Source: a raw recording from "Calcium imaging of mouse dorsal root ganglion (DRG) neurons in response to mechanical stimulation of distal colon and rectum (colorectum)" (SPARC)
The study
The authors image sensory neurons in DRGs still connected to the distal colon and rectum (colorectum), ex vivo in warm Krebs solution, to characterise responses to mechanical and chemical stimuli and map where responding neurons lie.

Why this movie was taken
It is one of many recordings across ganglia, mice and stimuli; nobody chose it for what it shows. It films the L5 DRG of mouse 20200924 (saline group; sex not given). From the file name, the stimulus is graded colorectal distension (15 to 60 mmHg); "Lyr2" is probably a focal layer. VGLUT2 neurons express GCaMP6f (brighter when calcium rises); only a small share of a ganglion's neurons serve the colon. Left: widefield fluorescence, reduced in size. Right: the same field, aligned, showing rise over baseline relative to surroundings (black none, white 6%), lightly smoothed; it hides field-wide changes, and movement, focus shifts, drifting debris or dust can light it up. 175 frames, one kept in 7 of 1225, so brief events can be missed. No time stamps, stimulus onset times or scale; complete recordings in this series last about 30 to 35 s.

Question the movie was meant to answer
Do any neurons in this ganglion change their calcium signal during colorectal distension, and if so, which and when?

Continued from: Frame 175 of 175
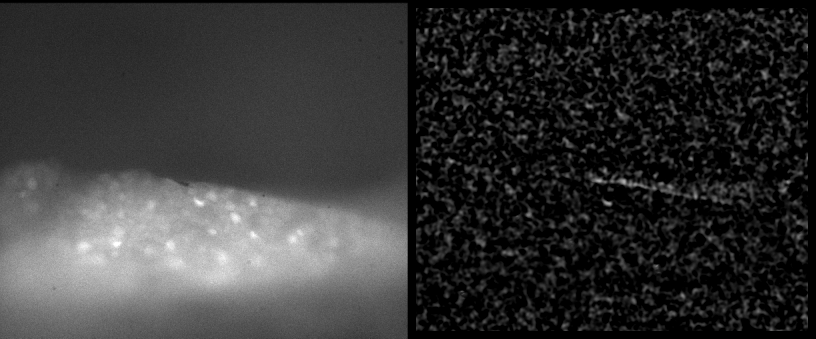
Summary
Stretch of the gut wall opens mechanically gated channels in colonic nerve endings. Their spikes can reach the soma in the DRG, where calcium entry brightens GCaMP6f. Here most neurons kept their resting brightness while the ganglion itself recorded the stimulus; times assume a 30 to 35 s recording. It slid away and back four times, at frames 9 to 31, 40 to 64, 73 to 96 and 105 to 129, each time farther, by about 0.7, 1.2, 1.7 and 2.4 soma diameters from its start. Four holds of about 5 s match the 15, 30, 45 and 60 mmHg steps of this preparation (PMC6513768), and the same frames recur in a sister recording of this ganglion and in another mouse, so each filling probably tugged the attached nerve. The tapering-end soma and many lower somata rose with every slide in proportion to it, while the margin, one crescent and the compact spot were strongest near the starting position. One compact signal beneath the margin, at frames 46 to 53 (about 8 to 11 s), rose and fell while the tissue was still, as a short burst would.

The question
The movie answers this only partly. One neuron probably changed its calcium: a soma-sized signal beneath the free margin, about 6% at its peak, absent at frame 44 and gone by 55. It began about 1.2 s into what was probably the 30 mmHg step and ended before release. It did not clearly return at 45 or 60 mmHg, whereas the few L5 colorectal afferents found earlier (7 of 791) were all high-threshold and responded at 30 mmHg and above (PMC6513768). So it cannot be called distension-evoked. The larger group rises follow tissue position without adapting, and go on following it as the ganglion creeps back after the last step, so I do not count them as responses. No sustained response is convincing, although pressure-graded firing hidden by movement, missed between kept frames or outside this focal layer cannot be excluded.

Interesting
1. One cell signalled briefly, for about 1.5 s. It is probably a real neuron, because it is soma-sized, fixed in place and independent of movement. Whether it is a rapidly adapting afferent or spontaneously active is unknown. Check all 1225 raw frames for a fast rise and slower decay, then repeat the distension and see whether it fires again at the same step, with colonic neurons retrogradely labelled.

2. The ganglion's own movement gives the missing stimulus times. Four graded slides are certain; that they are the pressure steps is very likely but not recorded. Log pressure alongside displacement, and compare with the gut mechanically isolated, which would also show whether pulling the nerve excites axons by itself.

3. A few dozen somata were persistently bright among dimmer neighbours. They could have higher resting calcium, more indicator or simply better focus. The difference is clear, its meaning uncertain. A calcium-insensitive reference label and optical sectioning, followed by potassium depolarisation, would separate these and show whether dim cells can respond; the same label would remove the position-linked brightening that mimics tonic stretch firing.

